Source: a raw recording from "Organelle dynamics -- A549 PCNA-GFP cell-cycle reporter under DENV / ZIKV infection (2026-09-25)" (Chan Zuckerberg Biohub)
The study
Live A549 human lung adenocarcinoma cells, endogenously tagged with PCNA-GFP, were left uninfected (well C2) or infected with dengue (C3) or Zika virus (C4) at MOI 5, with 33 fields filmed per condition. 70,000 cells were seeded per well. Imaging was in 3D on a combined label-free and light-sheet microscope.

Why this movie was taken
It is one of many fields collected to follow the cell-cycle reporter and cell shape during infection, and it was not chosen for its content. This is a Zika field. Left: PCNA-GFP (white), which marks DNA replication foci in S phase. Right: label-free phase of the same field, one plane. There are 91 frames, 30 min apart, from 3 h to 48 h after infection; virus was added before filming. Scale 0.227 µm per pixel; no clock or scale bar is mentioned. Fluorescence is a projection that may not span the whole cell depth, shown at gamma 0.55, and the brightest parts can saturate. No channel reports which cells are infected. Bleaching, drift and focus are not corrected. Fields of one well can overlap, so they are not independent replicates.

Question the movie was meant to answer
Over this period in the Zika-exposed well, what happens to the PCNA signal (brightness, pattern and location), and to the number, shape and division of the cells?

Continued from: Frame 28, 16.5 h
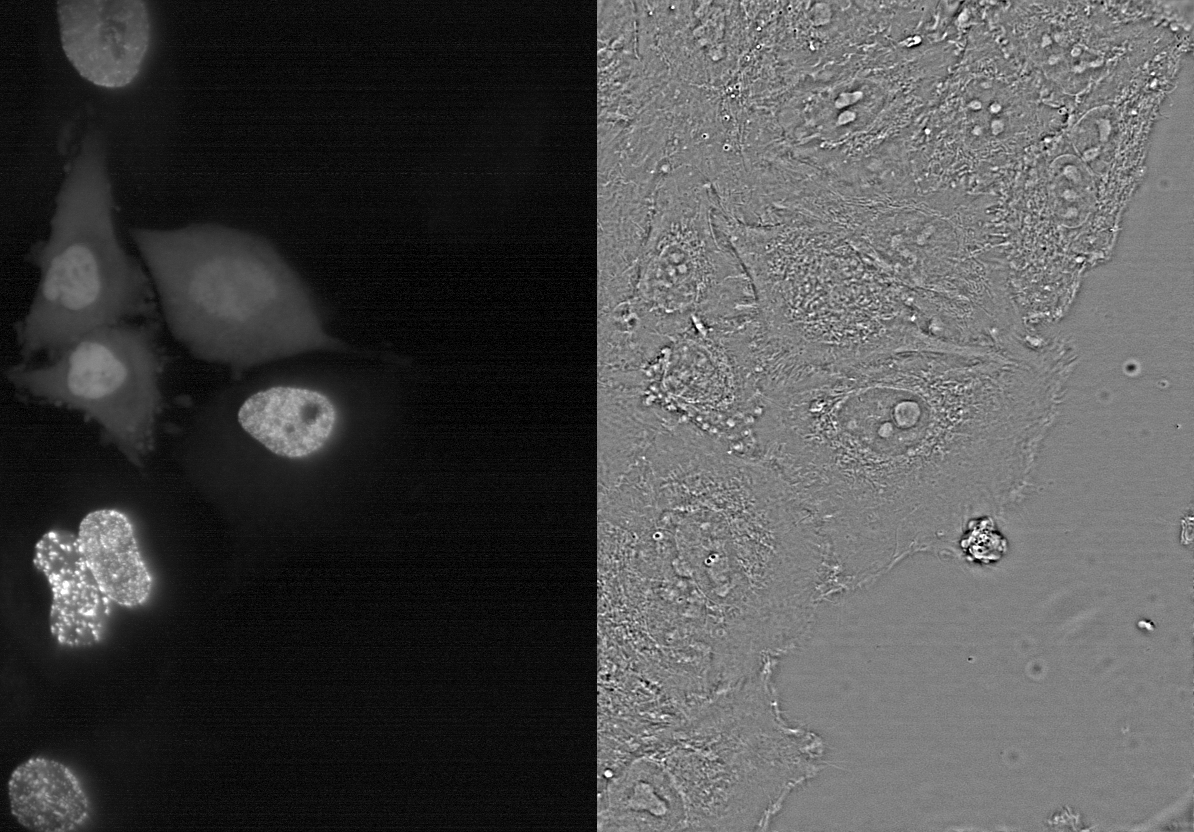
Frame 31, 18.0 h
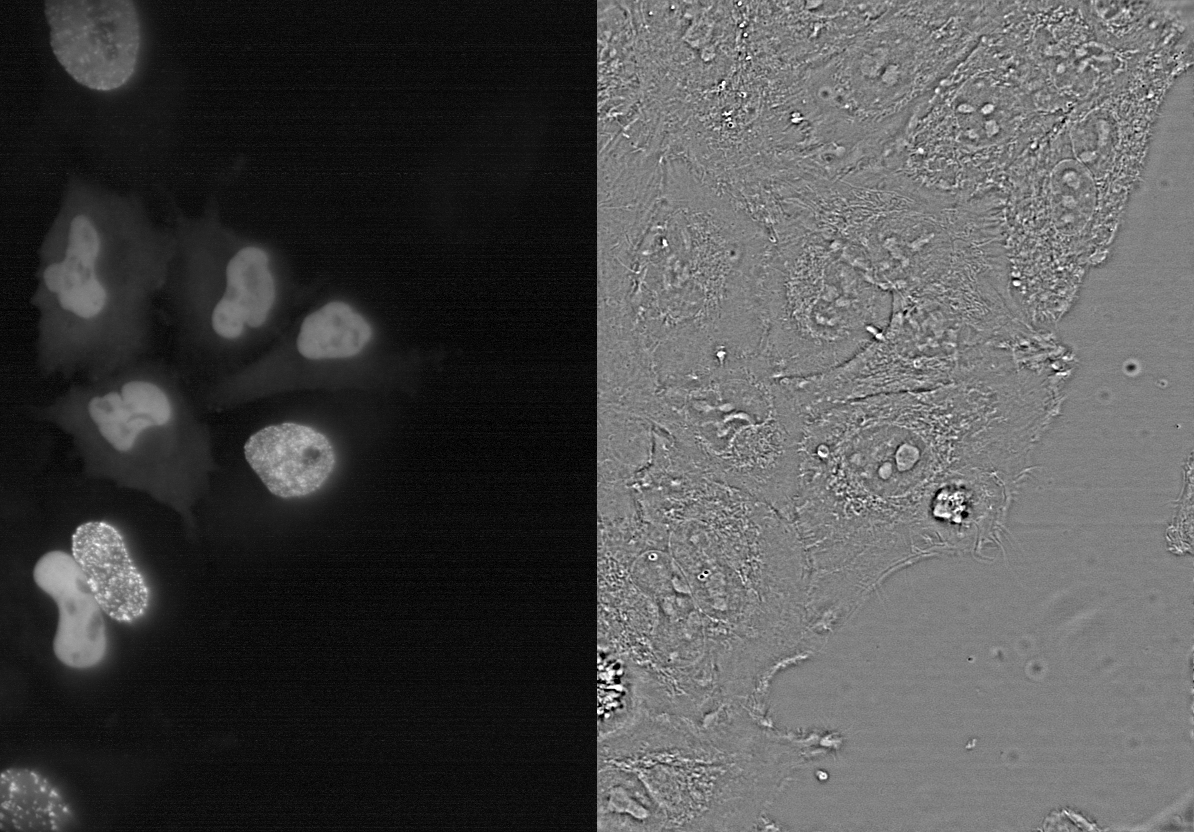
The middle cell finishes dividing. Its PCNA-filled body becomes two rounded daughters by 17 h, and by 17.5 h both are flat, with PCNA re-imported into smooth oval nuclei, so entry, cytokinesis and respreading took about an hour. All four new daughters are probably in G1: PCNA is smooth, and the cytoplasmic pool fades as import continues.

Three of the four nuclei become lobed. One middle-cell daughter starts oval and acquires a bulge by 18 h, favouring deformation by the spreading cytoskeleton over missegregation. Zika's perinuclear replication sites can indent nuclei in other work, but nothing here shows infection.

In the lower pair, the left nucleus completes replication: a few large foci at 17 h are cleared by 17.5 h, leaving smooth G2-like PCNA. It already carried early-S foci at 3 h, so its S phase lasted at least 14 h. The right develops sharper foci and a beaded rim, as in mid S. The newest entrant still replicates. A blebbed rounded cell, only partly visible at the field edge from 17 h, could be mitotic or dying.

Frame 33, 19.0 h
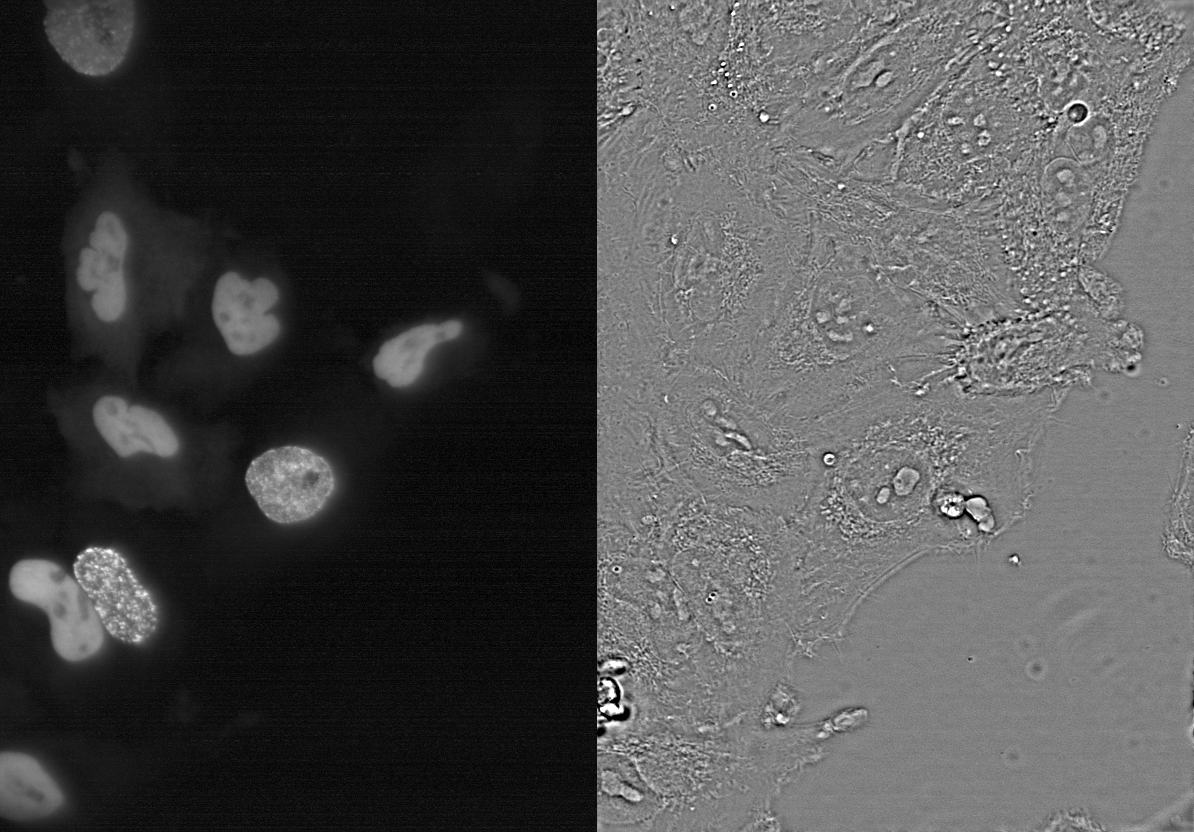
One middle-cell daughter uses early G1 to migrate into the free space. Its rear pulls away from neighbouring cytoplasm, leaving retraction fibres, while blebbed lobes containing faint PCNA push past the margin. Its nucleus, oval at 18 h, develops a narrow extension toward these lobes by 19 h; actomyosin force or confinement probably pulls or squeezes it forward. The other daughters' nuclei also change lobes within half an hour while PCNA stays smooth, strengthening cytoskeletal deformation over missegregation. Their cytoplasmic PCNA continues to fade.

The replicating cell at the lower edge completes S phase: its sparse, large foci at 18 h are gone by 18.5 h, leaving smooth, G2-like PCNA. The lower pair's right cell keeps its mid-S foci and rim, and the 11.5 h entrant gains patchier foci and peripheral points, suggesting progress toward mid S.

The rounded blebbed cell at the edge persists after 2 h, making death likelier than ordinary mitosis. The older remains swell into smooth blebs again. Infection status is still unknown.

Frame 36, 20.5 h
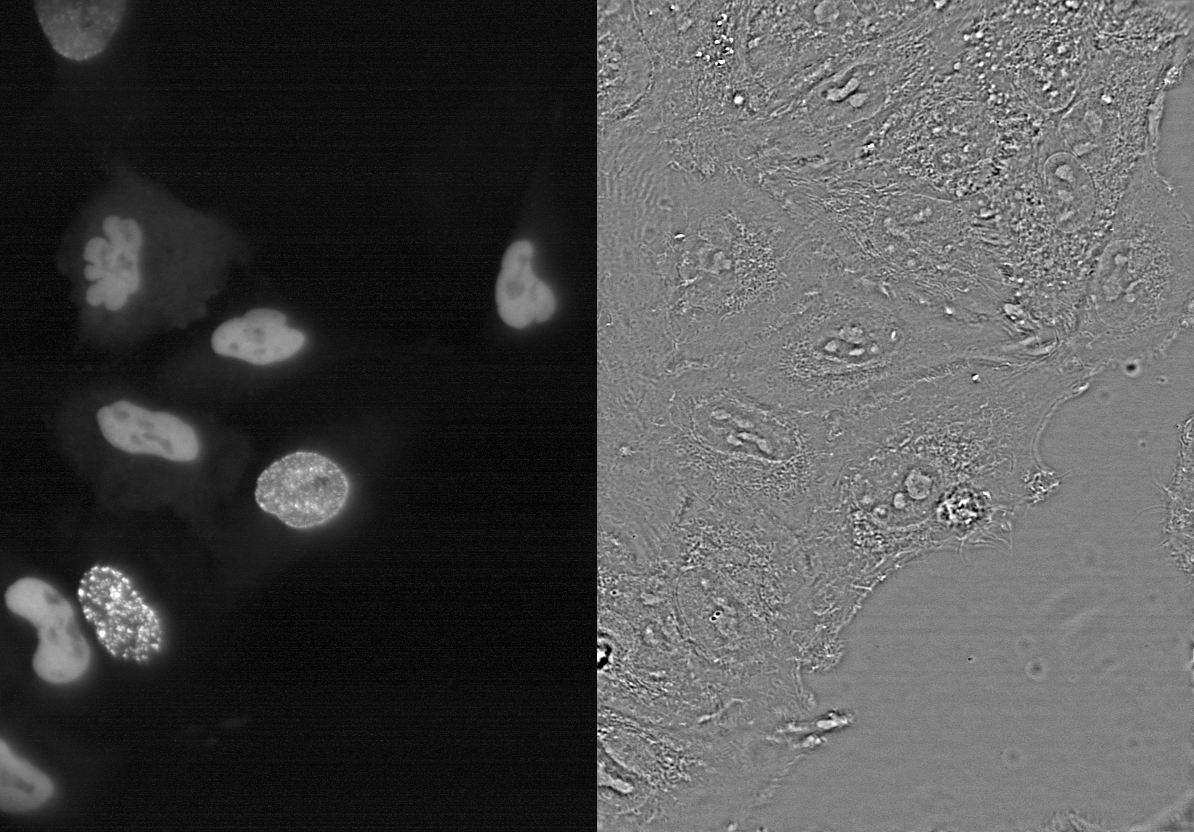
The migrating G1 daughter completes its move and spreads along the free edge. By 19.5 h it is compact, with its rear tethered by taut fibres. By 20 h its nucleus has moved forward, and by 20.5 h the cell is flat. The narrow nuclear extension is reabsorbed, so that deformation was reversible, as expected from migration forces.

The upper-left cell's daughters diverge. One nucleus elongates while its cytoplasmic PCNA keeps falling, from about 0.31 of the nuclear level at 16.5 h to 0.10 at 20.5 h, so import is nearly complete. The other becomes more deeply lobed and its cytoplasmic share levels off at 0.18 to 0.19. Uninfected daughters in this experiment can also keep such a pool for hours after division, so this is not by itself an envelope defect.

The 11.5 h entrant gains a PCNA-rich peripheral rim, consistent with mid S. The lower pair's right cell develops bolder, more separate foci, suggesting mid-to-late S after at least 14 h of replication. Its neighbour has stayed in G2 for 3 h, longer than the two cells already followed, but this is too early to call arrest.

The blebbed remains collapse into a granular body. No division or new death is visible.

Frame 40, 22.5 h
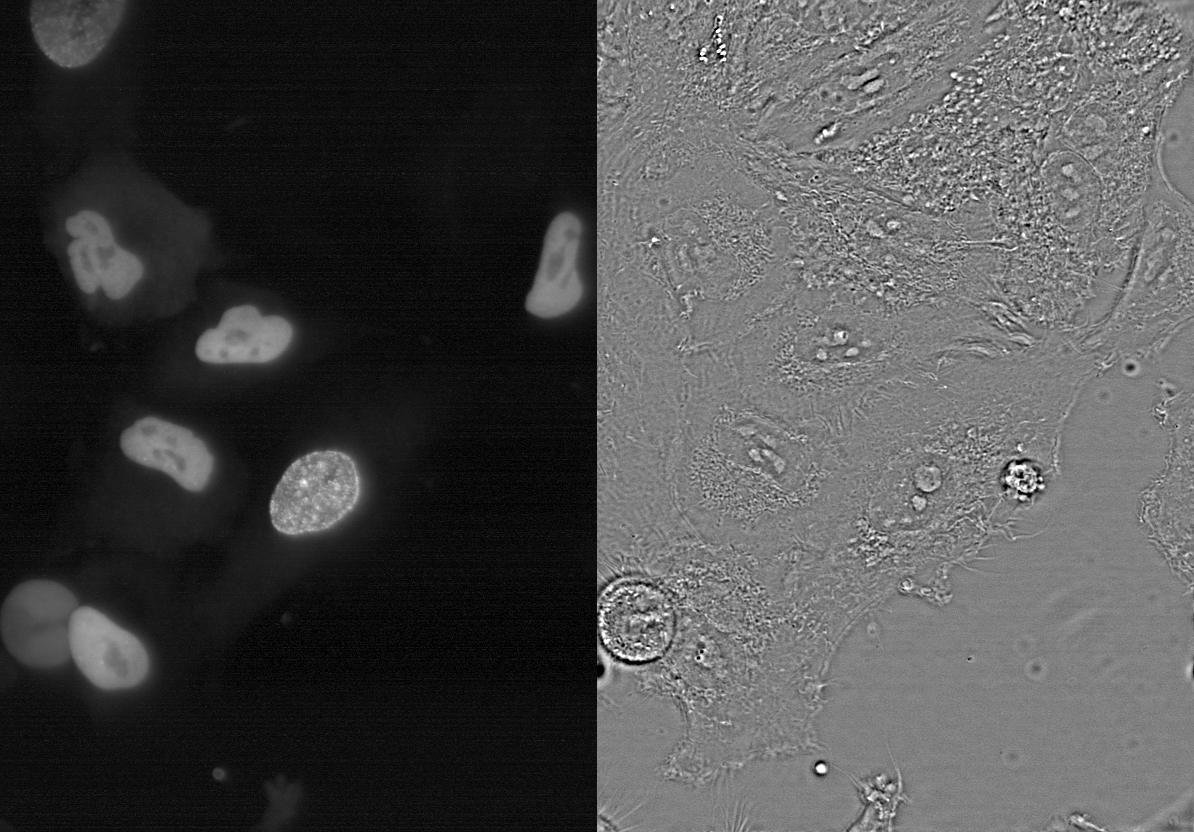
Two neighbours in the lower pair cross cell-cycle boundaries. The left cell leaves G2 about 4 h after finishing S phase: its nucleus is intact at 21 h, but by 21.5 h PCNA fills the retracting cell, so the envelope has broken down. It is a sphere by 22 h. A darker band excluding PCNA at 22 and 22.5 h is probably the chromosomes at a metaphase plate; no separation is visible yet. This removes the possible G2 arrest.

The right cell completes replication after at least 16 h. Its foci become fewer and larger, stand on a refilled nucleoplasm at 22 h and are gone by 22.5 h, leaving smooth, G2-like PCNA. The 11.5 h entrant keeps its mid-S rim and foci.

The upper-left daughter remains lobed with cytoplasmic PCNA, so slow import or a defect remains possible. A PCNA-dim upper cell looks more densely granular; vacuolation from stress or Zika is possible, but unproven without an infection marker.

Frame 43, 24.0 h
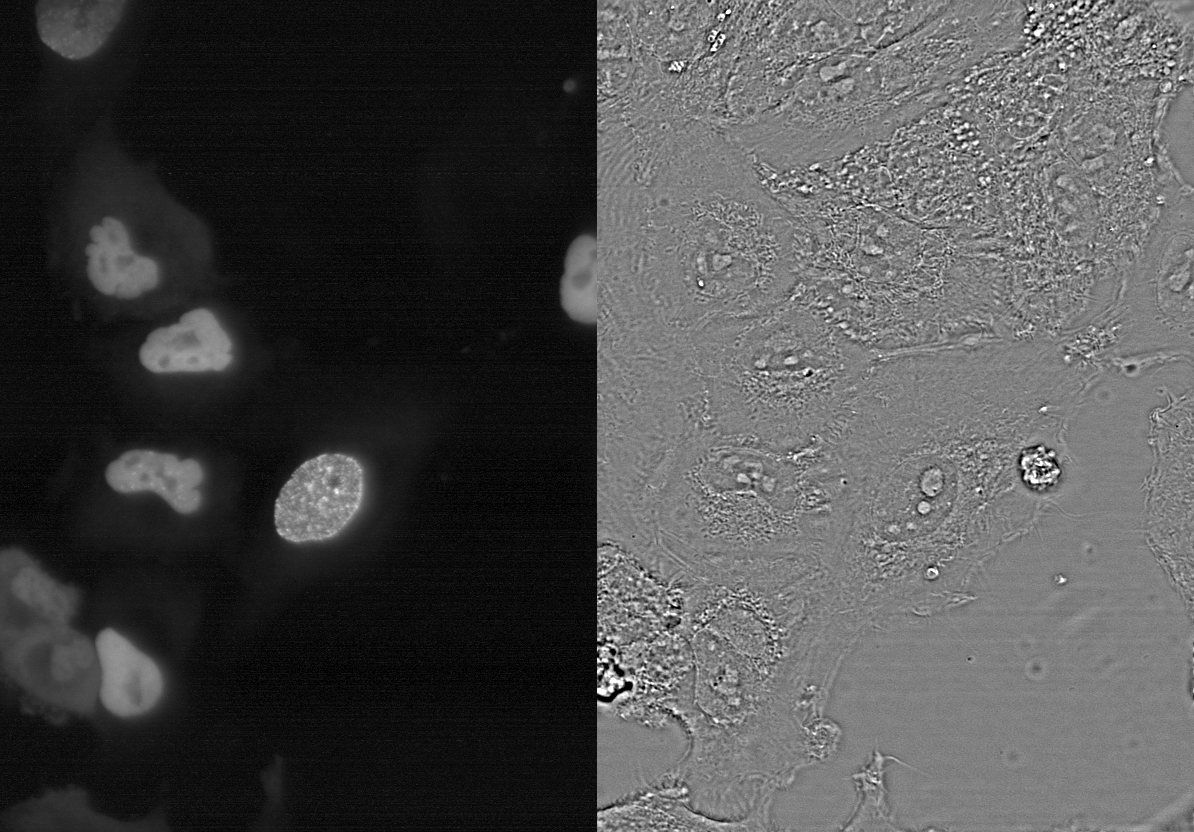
The lower pair's left cell completes mitosis, confirming that the PCNA-excluding band was its metaphase plate. Two rounded, blebbing daughters are separate at 23 h and flatten into angular shapes by 23.5 h, while PCNA remains mostly cytoplasmic. By 24 h each has a small, irregular nucleus brighter than its surroundings, so envelopes have re-formed and import has begun. Import lags behind spreading here, unlike in the middle cell's daughters, perhaps because envelope repair or chromatin decondensation is slower; half-hour sampling limits this comparison.

Their neighbour stays in G2, its smooth nucleus drawn into a teardrop, probably by pressure or traction as the daughters respread. The 11.5 h entrant keeps its rim and foci, still mid-S-like after 12.5 h.

The earlier daughters show no S-phase entry. One smooth nucleus bends and gains lobes. The upper-left lobed daughter still has about 0.15 of its nuclear PCNA level in the cytoplasm 8 h after division, slightly less than at 20 h. Uninfected cells in the same experiment can hold a similar or larger share that long, so slow re-import explains it without a damaged envelope. The granular upper cell persists without lysing.

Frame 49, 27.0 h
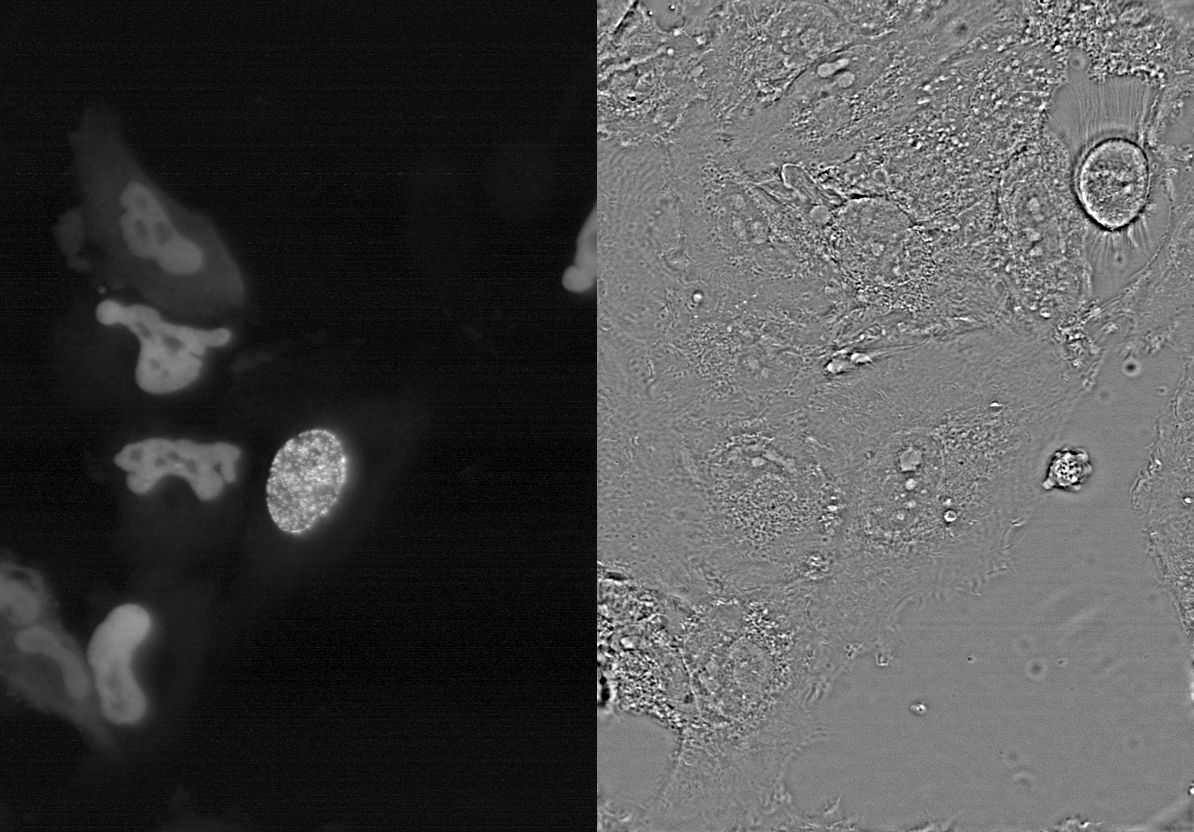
One upper-left daughter loses nuclear confinement of PCNA in interphase. Between 25 and 26 h its cytoplasmic share doubles, from about 0.16 to 0.33 of the nuclear level, while the nucleus dims; the nucleus keeps its outline and nucleoli, so this is not mitosis. Its import had been nearly steady for hours, so a new breach in the envelope or a pore failure fits better than slow post-mitotic import. The two newest daughters also have much cytoplasmic PCNA, but only 3 to 4 h after division, when re-import may still be under way.

The G1 daughters' nuclei are remodelled further, a pattern that gives infection somewhat more weight. One nucleus draws out two narrow arms, one ending in a bulb by 27 h. Another arches over a granular perinuclear zone and pushes out a bulb at 26 h that is no longer separate by 27 h. The G2 neighbour's nucleus bends into a bean, so recent division is not required. Zika replication compartments and cytoskeletal cages indent nuclei in other work; crowding and actomyosin force remain alternatives.

The 11.5 h entrant still replicates, its foci slightly bolder after 15.5 h. A few points in the arched nucleus at 24.5 to 25.5 h fade again, so no daughter clearly enters S phase.

A PCNA-dim cell rounds up abruptly at 27 h on retraction fibres, with a granular central band suggesting metaphase. Mitotic entry therefore continues.

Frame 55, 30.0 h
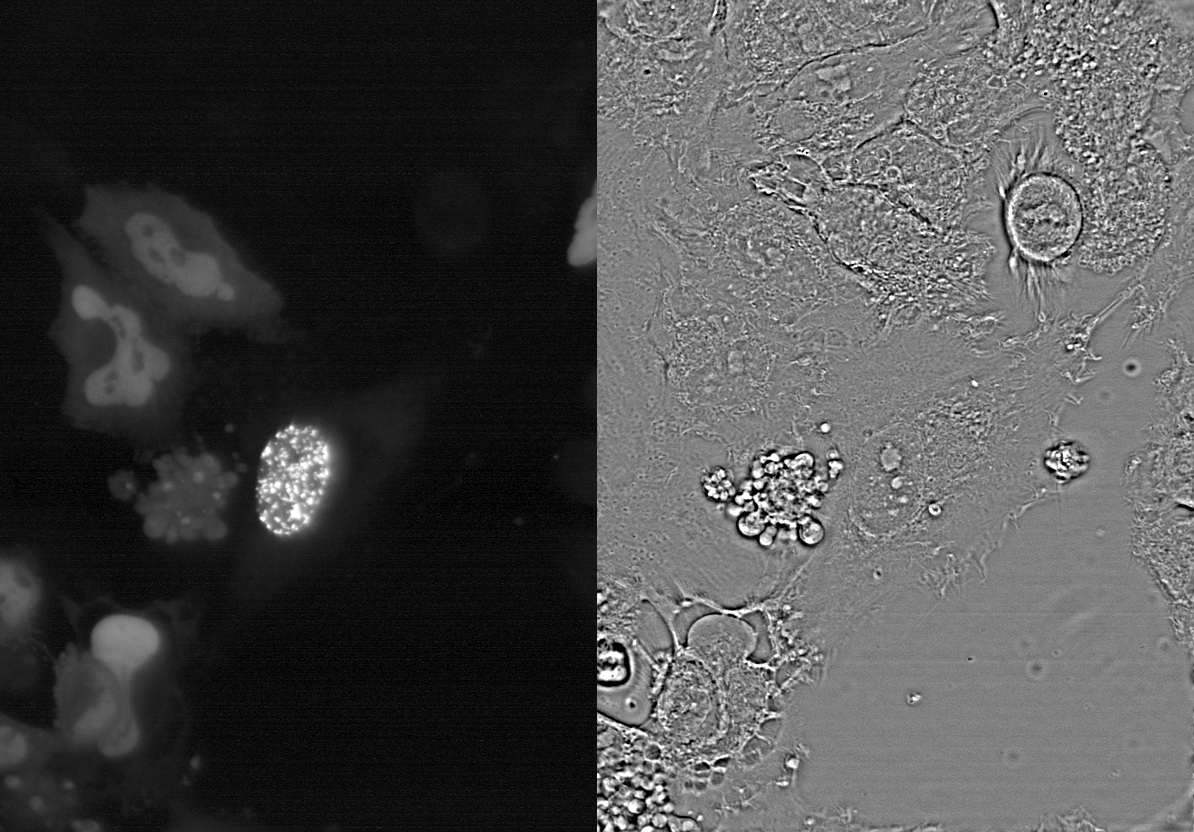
One G1 daughter of the upper-left cell dies abruptly. Its arched nucleus still holds PCNA at 29.5 h, but by 30 h the cell has collapsed into refractile blebs containing dim PCNA and brighter specks, as in apoptosis. A blebbing cell at the lower edge is probably dying too. Zika-induced death is plausible, but infection remains unmarked.

Two more cells lose nuclear confinement of PCNA without dividing. Between 27 and 27.5 h the cytoplasmic share jumps from about 0.09 to 0.26 of the nuclear level in the middle cell's armed daughter and from 0.13 to 0.24 in the bean-nucleus G2 cell, while both nuclei dim but persist. With the upper-left daughter's earlier leak, this makes three abrupt losses, which fit envelope rupture or faulty pores better than slow import. In other work dengue and Zika viruses alter nucleoporins, with their protease implicated (PMC7354628). The leaky G2 cell retracts into strands from 28 h, and its upper nuclear lobe swells.

The 11.5 h entrant's foci become bolder, suggesting late S after 18.5 h of replication. The PCNA-dim cell that rounded at 27 h has divided: two spreading daughters with their own nuclei lie side by side at 27.5 h. Its elongated neighbour rounds up at 30 h with a metaphase-like band.

